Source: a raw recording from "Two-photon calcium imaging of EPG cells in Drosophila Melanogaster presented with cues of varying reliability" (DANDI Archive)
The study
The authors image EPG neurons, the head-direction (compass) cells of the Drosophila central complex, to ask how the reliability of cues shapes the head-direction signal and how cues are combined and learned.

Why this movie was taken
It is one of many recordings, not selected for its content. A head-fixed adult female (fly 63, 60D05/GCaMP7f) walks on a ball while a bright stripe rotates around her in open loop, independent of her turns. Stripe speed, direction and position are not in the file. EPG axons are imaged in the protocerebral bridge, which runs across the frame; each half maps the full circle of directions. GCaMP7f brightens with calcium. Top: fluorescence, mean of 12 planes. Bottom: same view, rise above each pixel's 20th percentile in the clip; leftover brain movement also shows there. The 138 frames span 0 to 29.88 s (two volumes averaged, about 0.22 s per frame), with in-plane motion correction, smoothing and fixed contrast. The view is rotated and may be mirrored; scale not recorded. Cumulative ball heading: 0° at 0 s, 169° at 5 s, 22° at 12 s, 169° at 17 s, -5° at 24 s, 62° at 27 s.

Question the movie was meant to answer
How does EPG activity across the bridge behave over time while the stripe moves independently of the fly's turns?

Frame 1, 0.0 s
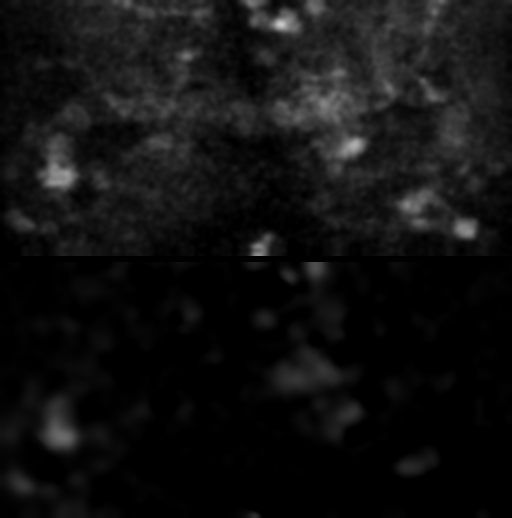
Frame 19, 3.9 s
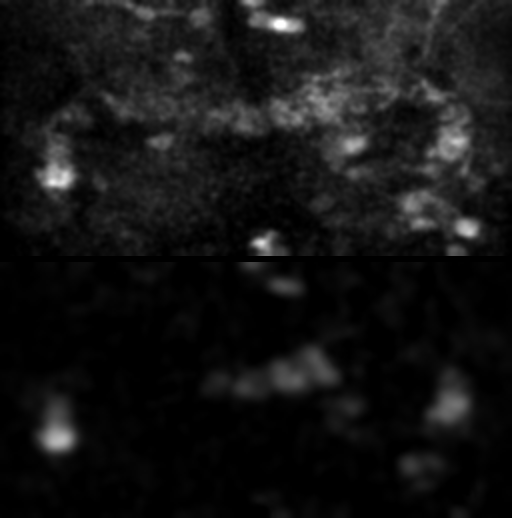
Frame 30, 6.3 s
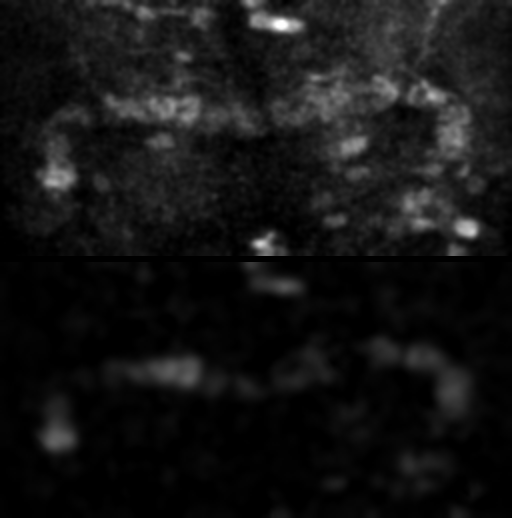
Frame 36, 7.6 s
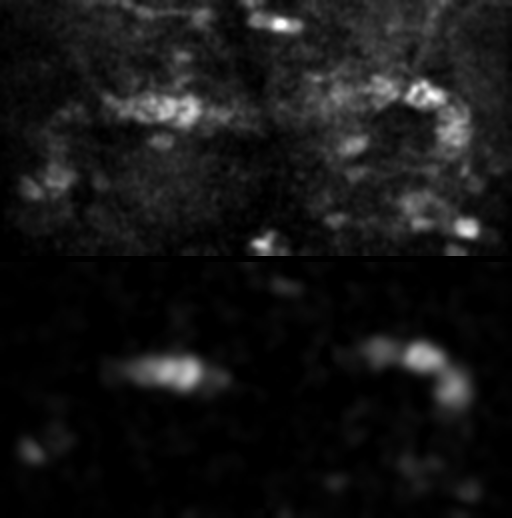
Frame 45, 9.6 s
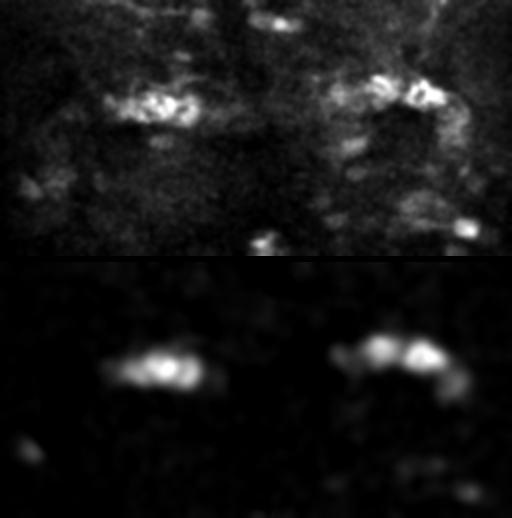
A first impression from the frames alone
Two kinds of transition on one ring: stepwise flow on one arc, flooding and replacement on the other. Frames: the return shifts (10.3-11.3 and 21.4-23.1 s) pass EPG activity from glomerulus to glomerulus with a clear leading peak, at least in the half with the outer bend. At the seam exits (6.3, 17.0, 28.4-29.2 s) both old peaks weaken, low calcium fills most of the arch including the trailing side, and a new peak grows in place. The mode repeats by heading. Established knowledge: ring attractors can move by flow for nearby input and by jumping for distant input. Inference: the seam bump may resist the advancing cue until the mismatch is large and then be replaced, while it follows more continuously on the other arc.

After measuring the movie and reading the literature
Fly compass signal lingers, smears, then switches sides
In two recordings of one fly, compass activity lingered in two roughly opposite zones and crossed quickly between them, sometimes smearing over the map, but the smearing was not reliably confined to one side of the ring.

Two decisive tests could not be run: unaveraged volumes, and lag behind the stripe, whose position is not in the file. What follows is counted in one fly.

EPG cells carry the fly's sense of direction as one bump on a ring, seen twice in the protocerebral bridge. The first reader saw smooth passage on one arc, flooding and replacement on the other.

The flooding is real, in 3 of 3 exits. Weak calcium spreads over most of the arch and vector strength falls from about 0.6-0.7 to 0.15, 0.27 and 0.09, with background and image position steady. Mean activity hardly changes.

The split by arc is not supported. Flow is clear in 1 of 3 exits (17.0 s) and 1 of 2 returns (22 s); exit 1 and return 1 are undecided, and the 28.8 s exit is diffuse, perhaps partly movement the other way. The 10.5 s return is smeared too. Smear does lean towards exits on average, but all exits exceeded both returns in only 20% of 400 perturbed analyses. Five events cannot exclude a tendency.

In the sister recording of this fly, standing still with the bump cycling at about 186 deg/s, 77 of 95 frames fall in two opposite zones and coherence is lower between them on both arcs, in bins of only 3-6 frames. Against this, the pattern weakened once the fly walked, and the lowest value then fell in a supposed favoured bin. Glomeruli 3 and 7 are dim there, so uneven brightness, plane averaging or my normalisation could create the zones. Frame averaging and indicator decay could also make a fast moving bump look smeared, and do suffice at 17.0 and 22 s, though not at 28.8 s.

Elsewhere, fly 66 shows arch-wide smears at many headings, fly 68 a mostly continuous sweep with pauses, closed-loop fly 34 mostly local moves, and fly 62 could not be decoded. The two-zone pattern is therefore seen in 2 of 2 recordings of one fly and established in none of the other four flies.

My reading, at about even odds, is stick-slip tracking between two favoured zones. The cause is untested. The fly's turning may set timing, as heading peaks near 2 of 3 exits, but heading samples end before the third.

The source passages do not describe this; Extended Data Fig. 7 uses the same stimulus and could not be seen. The nearest paper opened, a model, already has abrupt and gradual transitions on fly-like rings. What is left as new is small: both kinds of crossing in one real fly under a moving stripe.

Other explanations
1. Arc-specific mechanism (seam resists then is replaced, other arc flows): about 0.1. For: 6.3 and 28.8 s smeared, 22 s flows, smear measures lean to exits. Against: 10.5 s smeared, 17.0 s flows, standing same-fly movie smears on both arcs.
2. Ordinary fast flow blurred by 0.22 s frames and GCaMP7f decay: about 0.25 as the full account, a likely contributor everywhere. Fastest e-fold fall 0.36-0.5 s, an upper bound on decay. Short flow wins at 17.0 and 22.0 s, is not excluded at 10.5 s and loses at 28.8 s. Faster crossings have lower vector strength in fly 63 and fly 66 (Spearman -0.39, -0.32) but not fly 34 (0.01).
3. Self-motion conflict: about 0.3, compatible with the best explanation. Heading peaks at 5 and 17 s, near 2 of 3 exits, and falls through both returns; samples are 1 s apart and end at 27 s, so exit 3 is untested. Against it as whole cause: two zones while standing.
4. Dim glomeruli, 12-plane averaging or my ROI normalisation create the two zones: about 0.2. Normalising reveals the seam peak at 17.0 s; smears at 6.3 and 28.8 s remain in plain dF/F, but the dwell zones are not cleared of this.
5. Motion or focus artefact: under 0.05.

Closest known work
Nearest opened: PMC7419142 (keyword passages), Pisokas et al. 2020, model: the fly ring jumps abruptly and the locust ring moves gradually after sudden heading change; some settings give both. A jump is defined as intervening neurons not becoming maximally active. It cites Kim et al. 2017 for fly data fitting local excitation with global inhibition. Same: both modes on one kind of ring. Different: simulated sudden changes. Left as new: only that apparent flow and smeared crossing occur in one fly's bridge under an apparently smoothly moving stripe, with two dwell zones in 2 of 2 of its recordings.
PMC10060160 (opened, passages), Ajabi et al. 2023, mouse: population activity varies along a 'network gain' dimension that predicts reset speed. Different: mouse; here mean activity hardly changes.
PMC5440168 (opened, passage): cue jumps can reset the EPG bump, citing Seelig and Jayaraman 2015 and Kim et al. 2017.
PMC12321575 (source, opened, passages): the bump sometimes follows shifted cues.
PMC11537979 (abstract in search only): small networks can be near-continuous.
Kim et al. 2017 not found, not opened.

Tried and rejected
Phase from the first two principal components compresses non-uniform maps, so hand-set ROIs were preferred for fly 63; the other flies' dips still rest on it. Fly 62 could not be decoded. One-bump versus mixture fits were undecided for exit 1 and favoured one bump for return 1; the dynamic model left both undecided. Unaveraged volumes and stripe position were unavailable.

